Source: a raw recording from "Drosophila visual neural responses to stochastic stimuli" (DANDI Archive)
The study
The authors alter ion channel expression in single neuron types of the fruit fly motion-detection circuit and ask how the timing of inputs sets the speed tuning of the direction-selective T4 (light-edge) and T5 (dark-edge) cells. Mi1 is one of T4's excitatory inputs.

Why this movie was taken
It is one of many recordings made to compare manipulated flies with genetic controls. By its label, this female is a control: Mi1 driver, no manipulation. T4 and T5 in the optic lobe of the living fly express GCaMP6f (brighter when calcium rises), imaged by two-photon at 930 nm. Left: fluorescence at fixed contrast. Right: dF/F against each pixel's 25th percentile, black -55.5% to white +571.2%. The session included random gratings, but what was shown when in this clip is not stored. The clip is the first 59.69 s of a longer recording: 195 frames, each averaging 4 raw frames, about 0.31 s apart (assuming 13 Hz; a header says 3 Hz). Scale and orientation unknown. Frames were smoothed and appear already motion-corrected; black margins, jumps and edge signals may be artefacts, and stripes or uniform flicker are probably stray stimulus light. Bleaching was not corrected.

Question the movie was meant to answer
In a control fly, does T4/T5 calcium signal change during the session, and if so where and when?

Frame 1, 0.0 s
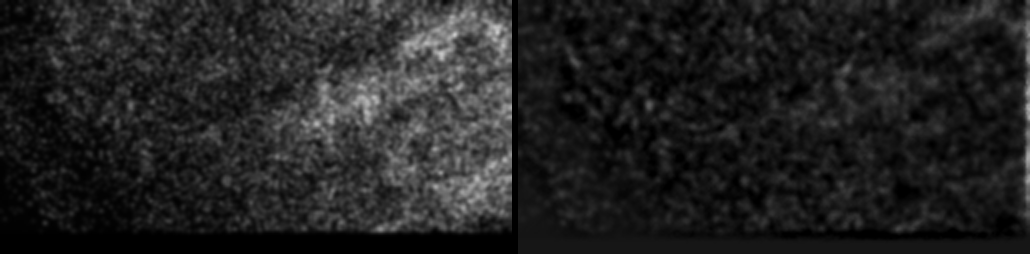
T4 and T5 are the fly's first strongly direction-selective neurons, and their calcium is what this recording follows. From other work, T4 dendrites in the medulla combine excitation from Mi1 and Tm3 with slower or inhibitory inputs such as Mi9, Mi4 and C3, offset in space. Motion in the preferred direction brings these inputs together in an order that depolarizes the cell, and calcium enters through voltage-gated channels. T5 does the equivalent for dark edges using Tm cells in the lobula. Both send axons to the lobula plate, where four layers each carry one direction. Because input timing should set which speeds drive T4 best, the study alters channels in cells such as Mi1; this fly carries the driver alone, so its Mi1 timing should be normal.

At the start, the T4/T5 processes look close to rest. GCaMP6f fluorescence is strongest in oblique bands of neuropil, probably layered axon terminals or dendrites, but this reflects how much indicator-filled membrane is there as well as resting calcium. The dF/F map is low and grainy, with only faint elevation along those bands and no distinct active terminals; in the close-up the mottling is no stronger than expected from photon noise. The bright strip at the field's border is probably a registration artefact.

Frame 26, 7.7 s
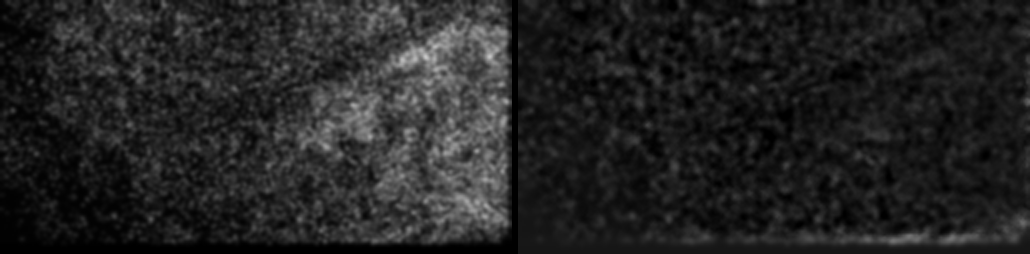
The T4/T5 processes stay near their resting calcium level over these eight seconds, with no sustained response in any part of the neuropil. The oblique bands keep much the same fluorescence, and dF/F there remains low and grainy. The one hint of activity is a faint rise along a band, with a small spot beside it, near 6.5 s, and it is gone by 7.7 s. A brief calcium transient in a few terminals could look like this, since GCaMP6f decays within about a second. However, the tissue was shifted against the field's edge at that moment, so brain movement sliding the bright band over dimmer pixels is at least as likely.

In other work, T4 and T5 have little spontaneous calcium activity and respond weakly to anything but preferred motion. This quiet therefore fits a blank screen or poorly matched stimulus, but without the stimulus record it says nothing about Mi1 input or tuning.

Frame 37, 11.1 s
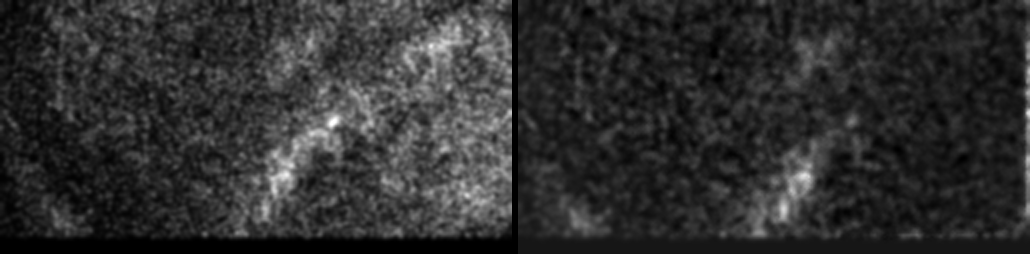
T4/T5 processes now leave rest, and they do so as light seems to enter the fly's view. From about 8.3 s the unlabelled background gains as much signal as the labelled tissue and levels off near 11 s, so this part is probably stray light from a brightening screen. On top of it calcium rises locally: a faint patch between the flank and the strongly labelled neuropil at 8.3 s strengthens by 8.6 s and moves inward, and by 11.1 s it is a sharp oblique band with bright spots, probably clusters of terminals or dendrites. A patch outside the dim flank shifts along its own arc over the same seconds, the upper part of the strongly labelled neuropil gains about a quarter near 10 s, and a patch lights above the main band at 11.1 s.

In other work neighbouring columns view neighbouring points in space, and T4 answers moving brightness increments while T5 answers decrements (PMC5582866). A light edge recruiting T4 cells in turn, while GCaMP6f fades behind it, is therefore the likeliest cause. The resting bands stay roughly in place, arguing against displacement. Two other control recordings of this protocol brighten and respond at the same time, which points to the stimulus. Its direction and speed are not known.

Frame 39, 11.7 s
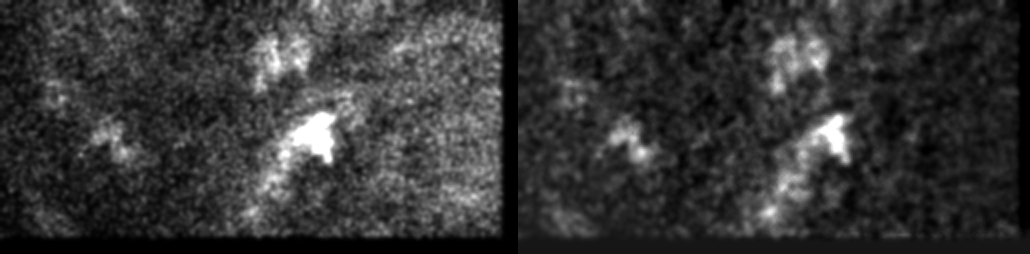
T4/T5 calcium now climbs steeply and at several separate sites within about 0.6 s. The upper end of the active band, marked by a single bright spot at 11.1 s, becomes a compact cluster by 11.4 s that reaches the top of the dF/F scale by 11.7 s, while the lower stretch stays active. The patch above it resolves into several bright clumps. Near the dim flank, one group of processes lights at 11.4 s and fades as another, further in, rises; the older patch below them dims.

The tissue shifts between 11.1 and 11.4 s, but calcium in the cluster keeps rising several-fold after most of that shift, so displacement cannot explain it. Probably motion reaching these cells' receptive fields aligns their inputs, and voltage-gated calcium entry amplifies the depolarization. Several sites could mean several edges or several retinotopic layers. The probable stray light raises every part of the field equally and has almost stopped growing, so it cannot produce these clusters. The strongly labelled neuropil adds nothing beyond that light; its cells may prefer another direction or view elsewhere.

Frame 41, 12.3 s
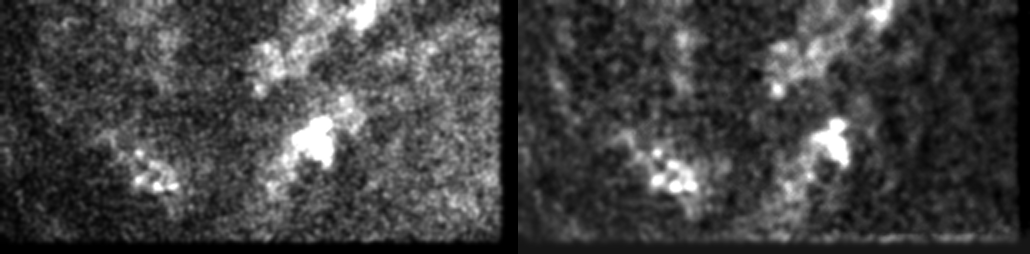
T4/T5 activity is now travelling through the neuropil as a wave. Near the dim flank, the active group becomes a row of about six spots by 12.0 s; by 12.3 s the inner spots have brightened strongly while the outer end has faded. This handover strengthens the case for neighbouring columns being recruited in turn by a moving edge or bar, with each spot probably one or a few terminals or dendritic tufts. The upper patch also spreads obliquely, reaching an intensely active site at the field's upper edge by 12.3 s, and a fainter streak rises between it and the flank.

The compact cluster on the main band stays at the top of the scale in place, while the stretch below it dims. Tissue drift would not move some sites and spare this one. Its persistence could reflect continued drive or slow GCaMP6f decay from very high calcium; display clipping hides which. The strongly labelled neuropil still responds little. Activity advances in different directions at different sites, perhaps because separate neuropils or layers map visual space differently.

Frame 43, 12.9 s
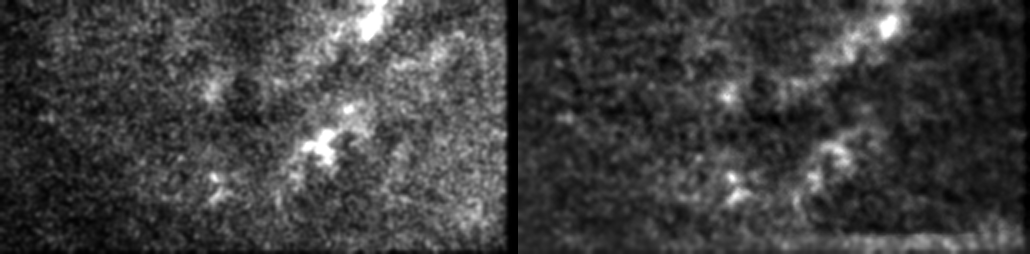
T4/T5 drive is now ending at some sites while it passes on at others. The compact cluster on the main band falls from the top of the dF/F scale to a moderate arc within 0.6 s. The drop begins by 12.6 s, before a small tissue shift at 12.9 s, so displacement cannot explain all of it. Probably the moving feature has left those cells' receptive fields: depolarization ends, calcium is pumped or buffered away, and GCaMP6f unbinds it over a few hundred milliseconds. This makes slow clearance of very high calcium a weaker explanation for the cluster's earlier persistence; continued drive until about 12.3 s fits better.

Near the dim flank, the wave continues inward: new spots light by 12.6 s, and by 12.9 s only the innermost pair remains. The upper patch loses its lower clumps but keeps its intense site, whose slight displacement matches the tissue shift. A spot between this patch and the flank brightens at 12.9 s, possibly the next step of the earlier streak.

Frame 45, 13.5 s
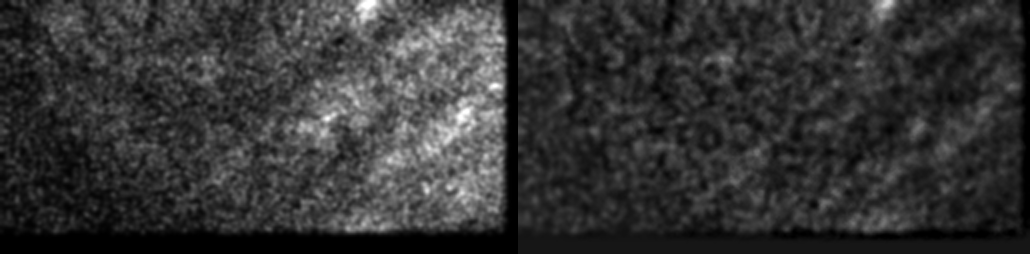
T4/T5 activity leaves the main band, flank and upper patch, and it is being taken up further in. By 13.2 s the main-band arc, the inner flank pair and the spot above it have lost most of their dF/F, and by 13.5 s they are near baseline; the intense upper site persists, smaller and cut by the field's edge. Meanwhile the strongly labelled neuropil, silent until 12.9 s, brightens along an oblique band from 13.2 s. By 13.5 s it has gained nearly 40% over rest once background light is allowed for, although the dF/F map shows only a faint streak because its resting fluorescence is high.

The probable stray screen light stays high throughout. An edge that has moved on to columns served by this neuropil therefore explains the pattern better than a stimulus going dark. In the cells already passed, calcium extrusion and buffering outpace entry, with GCaMP6f following over a few hundred milliseconds; the upper site probably lost its drive last.

The large tissue shift comes only at 13.5 s, after most of the fall and after the new band has begun to rise. A focus change could still sharpen that band.

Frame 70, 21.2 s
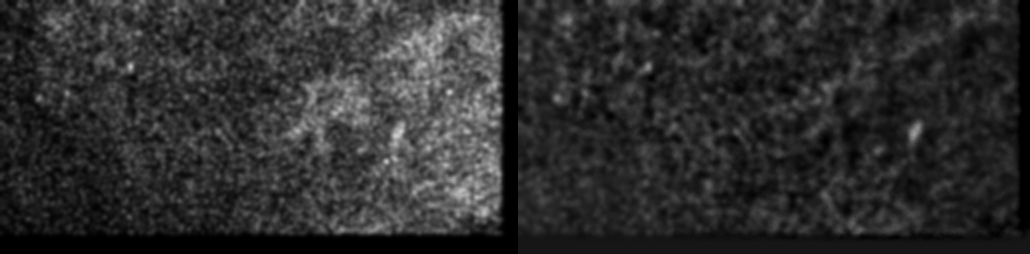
T4/T5 calcium finishes its passage through the strongly labelled neuropil and the tissue then rests, although the screen probably stays lit. The oblique band that began to rise near 13.2 s peaks at about 14.5 s, close to 60% above rest, and fades by 15.7 s; the intense upper site is nearly gone by 14.5 s. Later tissue shifts of similar size, such as that at 17.2 s, do not brighten this neuropil, so sideways displacement is not the cause, though some change of focus is possible. This looks like the last step of the response, with calcium cleared as drive ends.

From about 16 s no band responds, yet the unlabelled background remains raised by as much as the labelled tissue. A bright but unchanging field thus leaves T4/T5 near rest, as expected for cells that need motion.

At 21.2 s a compact spot appears beside the strongly labelled neuropil, with two smaller ones in the dim flank. The compact spot has appeared at the same place whenever the tissue shifted this way, as at 4.3, 6.5 and 16.9 s. It is therefore most likely resting indicator sliding across the field, not calcium entry.

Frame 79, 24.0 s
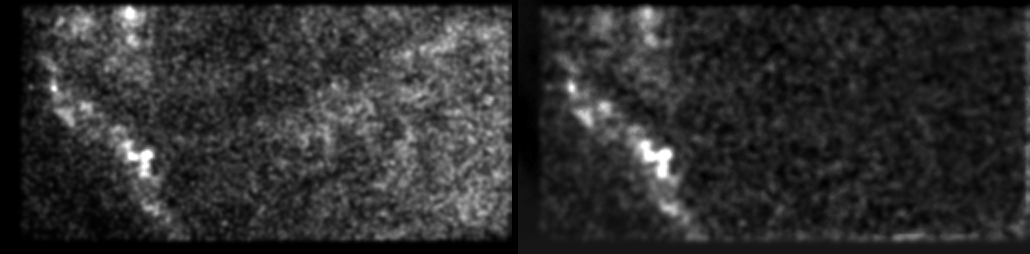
T4/T5 calcium now surges in a new set of processes, in the dim flank, while the strongly labelled neuropil stays at rest. The small spots at 21.2 s were gone by 21.5 s and the tissue was quiet through 23.1 s. At 23.4 s a short, beaded arc lights at the flank's outer end. By 24.0 s activity runs obliquely from there to the lower edge, with one cluster at the top of the dF/F scale, and clumps above it brighten too.

The uniform background, probably stray screen light, has been falling since about 21.5 s, so these cells respond as the view darkens. T5 prefers moving brightness decrements (PMC5582866), which makes T5 processes and a dark edge the likely source. The outer sites stay active as the inner ones join, so the edge probably recruits neighbouring columns faster than GCaMP6f decays. These processes are dim at rest yet now outshine everything in raw fluorescence, which suggests low resting calcium rather than little indicator. The field shifts by 23.7 s, but the arc appeared earlier, making displacement alone unlikely. The earlier main band stays silent, perhaps because this edge has not reached its receptive fields.

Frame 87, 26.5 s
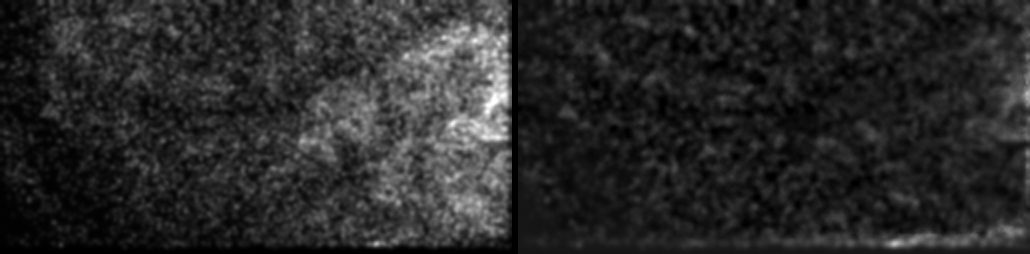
The T4/T5 response leaves the flank and crosses the rest of the imaged neuropil before it ends. At 24.3 s the central flank cluster is still at the top of the dF/F scale, while the outer sites have dimmed and a spot further inward has brightened. By 24.9 s the cluster has collapsed to a faint trace. Activity, weaker but widespread, has by then reached the neuropil between flank and main band and the main band itself, peaking there at about 24.6 to 25.2 s. The upper part of the strongly labelled neuropil follows, over 40% above rest at 25.5 s, and its inner part brightens last, at 26.5 s.

This order, flank to main band to strongly labelled neuropil, supports a dark edge moving across neighbouring columns, with T5 the likelier source as the background light sinks to its dark level. Calcium is probably pumped out behind the edge, with GCaMP6f following. The resting pattern of the strongly labelled neuropil remains recognisable and the tissue barely moves between 24.6 and 26.8 s, so a new focal plane is an unlikely cause of the late brightening. Its dF/F looks small because the tissue is bright at rest.

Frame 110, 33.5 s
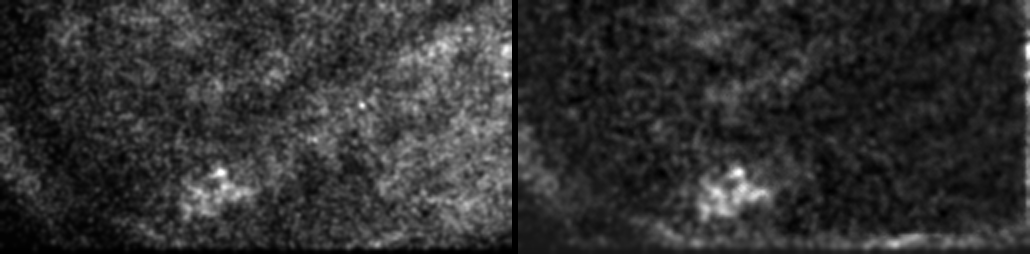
T4/T5 processes rest for about six seconds, then a compact group fires a strong calcium response as light returns. The strongly labelled neuropil is back near baseline by 27.1 s. Through 32.3 s dF/F stays low and grainy and the background is at its dark level, as expected when nothing moves in view.

From 32.6 s the background climbs equally in labelled and unlabelled tissue, probably as the screen brightens again. Between 32.9 and 33.5 s, calcium rises in a cluster of clumps between the dim flank and the strongly labelled neuropil, where the first response began at 8.3 s, some 24 s earlier. A fainter oblique streak and patch rise above it, and the patch outside the flank lights again in its former place. T4 cells meeting a light edge are the likely source, their inputs aligned enough to open calcium channels.

The outer patch was active during the first brightening but not when the view darkened at 23 to 26 s. That would suit a site holding only T4, such as its dendrites, though the anatomy is not known.

The tissue shifts at 33.2 s, but nothing nearby was bright enough beforehand to produce the cluster by sliding.

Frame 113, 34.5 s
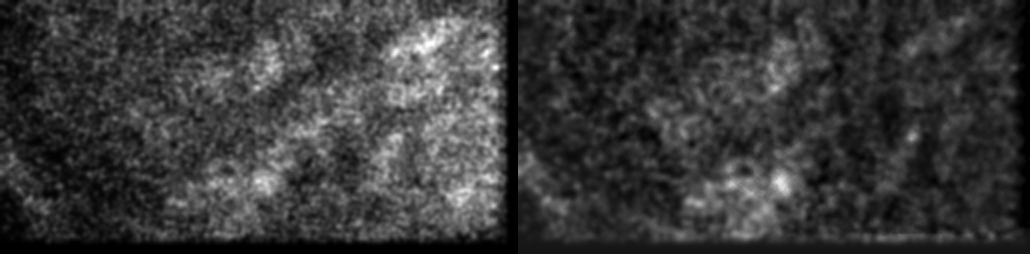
T4/T5 activity is now being handed along the main band, the step missing at 33.5 s. The first clumps stay bright at 33.8 s while weaker calcium extends toward the strongly labelled neuropil. They then dim, and by 34.5 s the strongest site is a compact spot at the inner end of the group, with diffuse signal behind it. The field slips the opposite way at 34.5 s, so drift should not have carried the activity inward. An edge has probably moved on to neighbouring columns, while GCaMP6f decays in those already passed. The shift has the same sense as at 8–11 s, so similar motion may have recurred; the patch outside the flank also moves along its arc as it did then.

The streak above persists and strengthens into clumps, so it is a real response. The strongly labelled neuropil joins at 34.2 s, before the field slips, and its upper part is nearly 40% above rest at 34.5 s after allowing for background light. Calcium entry is the likelier cause, its dF/F muted by high resting fluorescence; a focus change is possible but less needed.

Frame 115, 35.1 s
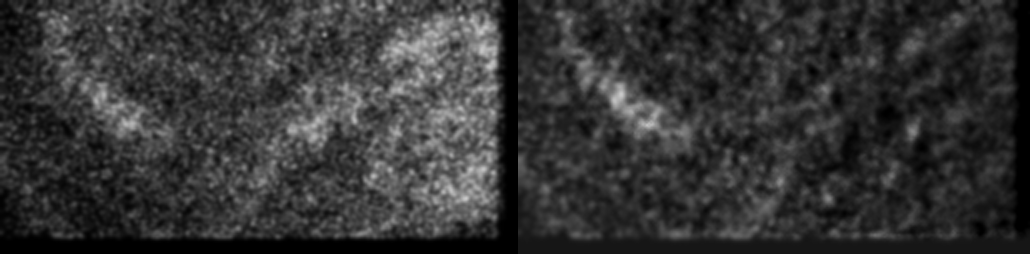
T4/T5 activity now switches sites: the main band falls quiet while processes along the dim flank fire. Only a weak patch is present at the flank's inner end at 34.5 s. By 34.8 s that end holds bright clumps, with a fainter tail toward the outer end. By 35.1 s the clumps sit further out and the tail is longer, but the response is weaker. The strongly labelled neuropil hardly moves between these last two frames, so outward handover between neighbouring columns is more likely than tissue sliding, although local distortion could contribute.

This sweep runs opposite to those at 12 and 24 s, so direction along this arc is not fixed.

The main-band cluster shrinks to a spot with a weak trail by 34.8 s and is nearly gone by 35.1 s, and the streak above it fades too. The strongly labelled neuropil also dims. The uniform background stays high, so the screen has probably not darkened. The edge has more likely left these receptive fields and reached those of the flank cells, ending drive in one place while aligning inputs in the other. A focus change could contribute to the abrupt switch.

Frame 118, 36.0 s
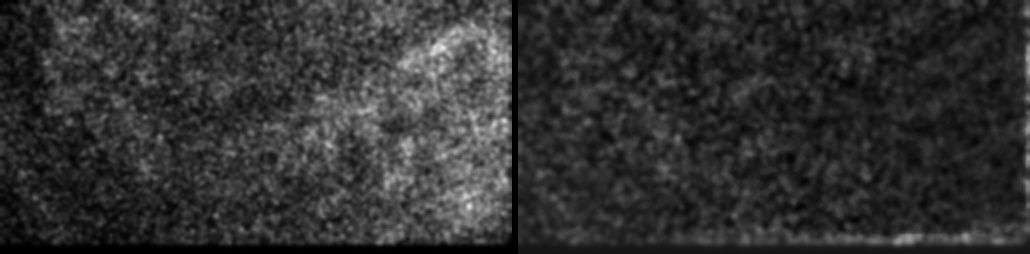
The flank's T4/T5 response completes its outward sweep and then ends, leaving the imaged neuropil at rest. By 35.4 s the inner stretch has faded to a weak trail, while calcium is concentrated in a few bright clumps nearer the outer end. The strongly labelled neuropil shifts the opposite way in that frame, so tissue drift cannot have carried the activity outward. This strengthens the case for handover between neighbouring columns, probably as an edge or bar crosses their receptive fields.

By 35.7 s the outer clumps have almost vanished, and by 36.0 s dF/F is low and grainy. Probably the feature left these cells' receptive fields or the motion stopped; voltage-gated entry then falls and calcium is cleared. Losing most of the signal in about 0.3 s is fast even for GCaMP6f, so a focus change may have helped, although the flank's faint outline remains visible. No other band takes up the activity.

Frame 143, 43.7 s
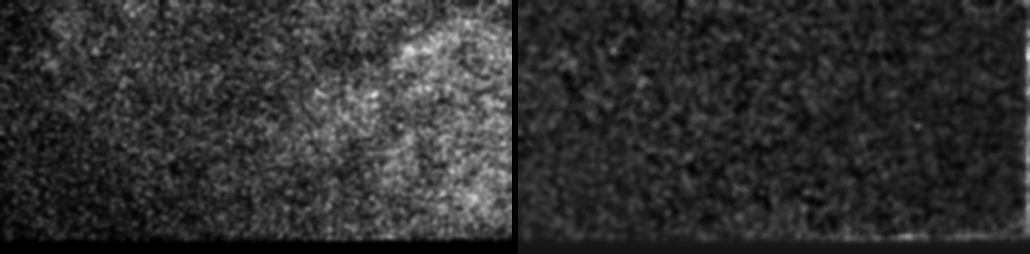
T4/T5 processes stay at rest for nearly eight seconds after the flank's sweep, with no band regaining calcium. dF/F remains low and grainy in the main band, the flank and the strongly labelled neuropil. The unlabelled background stays raised by as much as the labelled tissue, so the fly is probably facing a bright screen. Darkness is therefore not what silences the cells. A static or poorly matched pattern leaves T4 and T5 inputs unaligned and voltage-gated entry low, as it did from 16 to 21 s.

This rest also works as a control for movement. The tissue shifts clearly at 37.2 and 42.5 s, yet produces only faint streaks and a small weak spot beside the strongly labelled neuropil, none of which lasts. The spot is the one that appeared with the same displacement at 21.2 s. Sideways drift of this size therefore does not create the intense clusters seen around 12, 24 and 34 s, nor the broad rises of the strongly labelled neuropil that followed them, which strengthens their reading as calcium responses. The silence between them suggests episodic drive rather than ongoing spontaneous activity.

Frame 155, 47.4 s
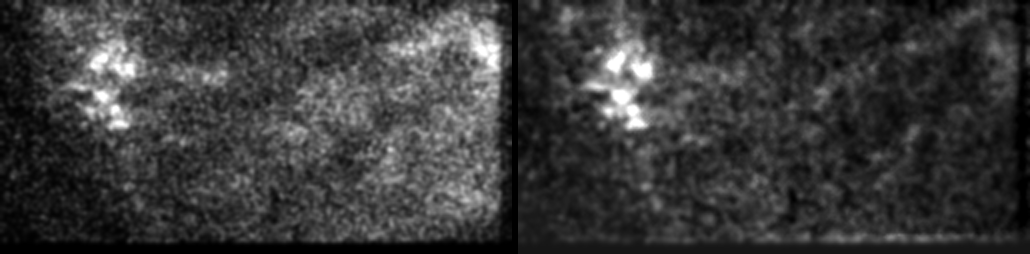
After about nine seconds of rest, T4/T5 cells fire again, starting in the strongly labelled neuropil and passing outward to the dim flank. At 44.9 s the innermost part of that neuropil brightens broadly, about 50% above rest, and fades by 45.8 s. The tissue shifts then, but the rise persists at 45.2 s under a displacement that had no such effect at 41.2 or 42.2 s. At 46.5 s spots light midway between main band and flank, and by 46.8 s they form a broad patch with a faint tail toward the lower edge. By 47.4 s several clumps in the flank are at the top of the dF/F scale, while the first site keeps only a weak streak. The strongly labelled neuropil shifts far less than the activity does, so drift cannot explain the displacement.

The uniform background falls from about 45.5 s, so the view is probably darkening and a dark edge driving T5 is the likely cause. Its path is the reverse of that at 23 to 26 s, when flank led and strongly labelled neuropil followed. The streak is probably GCaMP6f still decaying in columns already passed. The stronger outer clumps may reflect better-placed receptive fields.

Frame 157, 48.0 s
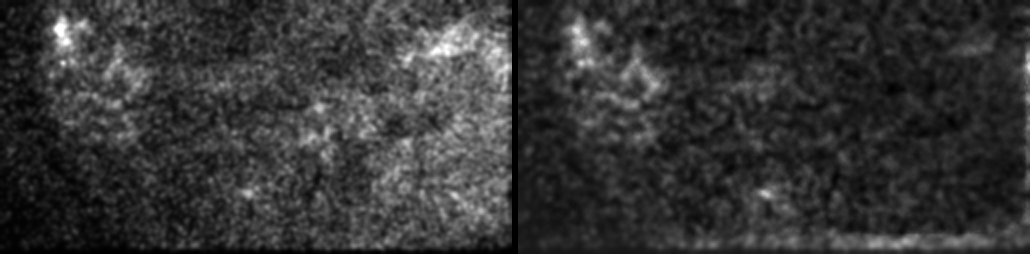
T4/T5 calcium in the flank now decays in the order in which the cells were recruited, and activity fades toward the outer end. At 47.7 s the inner clumps have already dimmed while the two further out remain near the top of the dF/F scale. By 48.0 s these too have collapsed to a faint mesh, and the main signal is at the outermost tip. The tissue shifted inward by 47.7 s, against this progression, so drift did not create it. Probably a dark edge left these receptive fields in turn, ending voltage-gated entry so that calcium was cleared; the background light is still falling.

The tip fits as the next step of this sweep. It stays well above rest in raw fluorescence with background light removed, and its modest dF/F partly reflects brighter resting tissue. The upper part of the strongly labelled neuropil is also raised, about 50% at 47.7 s and 40% at 48.0 s. Its cells may be responding to a second edge or to another part of the same one, though a focus change could contribute to both.

One small spot appears at 48.0 s near where the main-band response first began, possibly calcium entry in a single terminal; it needs persistence or spread to count as renewed drive.

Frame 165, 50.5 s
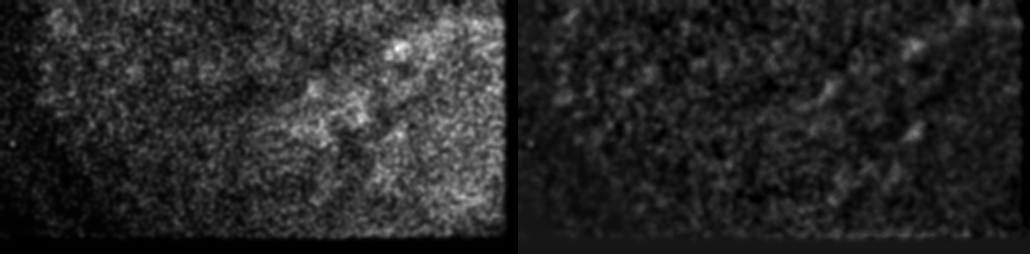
The flank's T4/T5 response finishes decaying and the imaged neuropil returns to rest as the view darkens. The outermost tip loses much of its signal by 48.3 s and is at baseline by 48.9 s. The upper part of the strongly labelled neuropil stays over 40% above rest at 48.3 and 48.6 s while the tip dims, then fades by about 49.8 s. The two sites thus end in sequence, which a single focus change does not easily explain. The tip was more likely the last step of the outward sweep, with calcium cleared and GCaMP6f following over a few hundred milliseconds.

The small spot near the start of the main band weakens by 48.3 s and is gone by 48.9 s without spreading, so it was not renewed drive. dF/F then stays low and grainy through 50.2 s, and the uniform background reaches its dark level by about 50.5 s. At 50.5 s a few weak spots appear beside and along the strongly labelled neuropil, but the tissue shifts in the same frame, so displacement is at least as likely as calcium entry.

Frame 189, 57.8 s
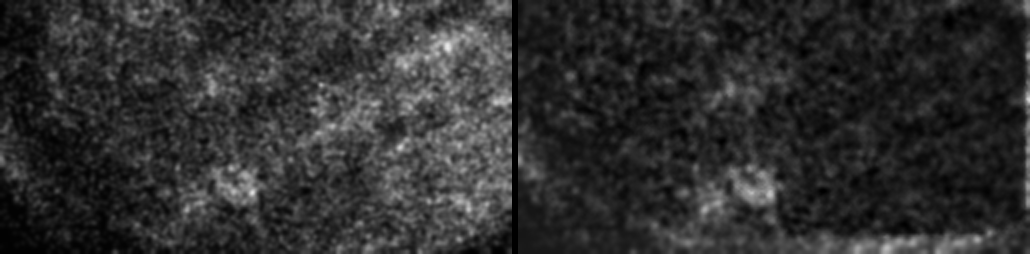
T4/T5 processes rest for about six seconds in what is probably darkness, then a small group begins a new calcium response as light returns for the third time. The weak spots at 50.5 s are gone by 51.7 s, so they were not sustained drive, and dF/F stays low and grainy through 56.6 s with the background at its dark level.

From about 57.2 s the background climbs equally across labelled and unlabelled tissue, and calcium rises with it in a compact clump between the dim flank and the strongly labelled neuropil. By 57.8 s a smaller clump lies beside it toward the flank, a weak patch above them, and the patch outside the flank is active again. This repeats the pattern at 8.3 and 33 s, each about 24 s apart, so the same columns are probably meeting another light edge, with T4 the likely source. The strongly labelled neuropil adds nothing beyond the background, so the clump is a local response.

The clump is already present at 57.2 s, before the field shifts at 57.5 s, so displacement did not create it. No handover is clear yet, and direction remains unknown.

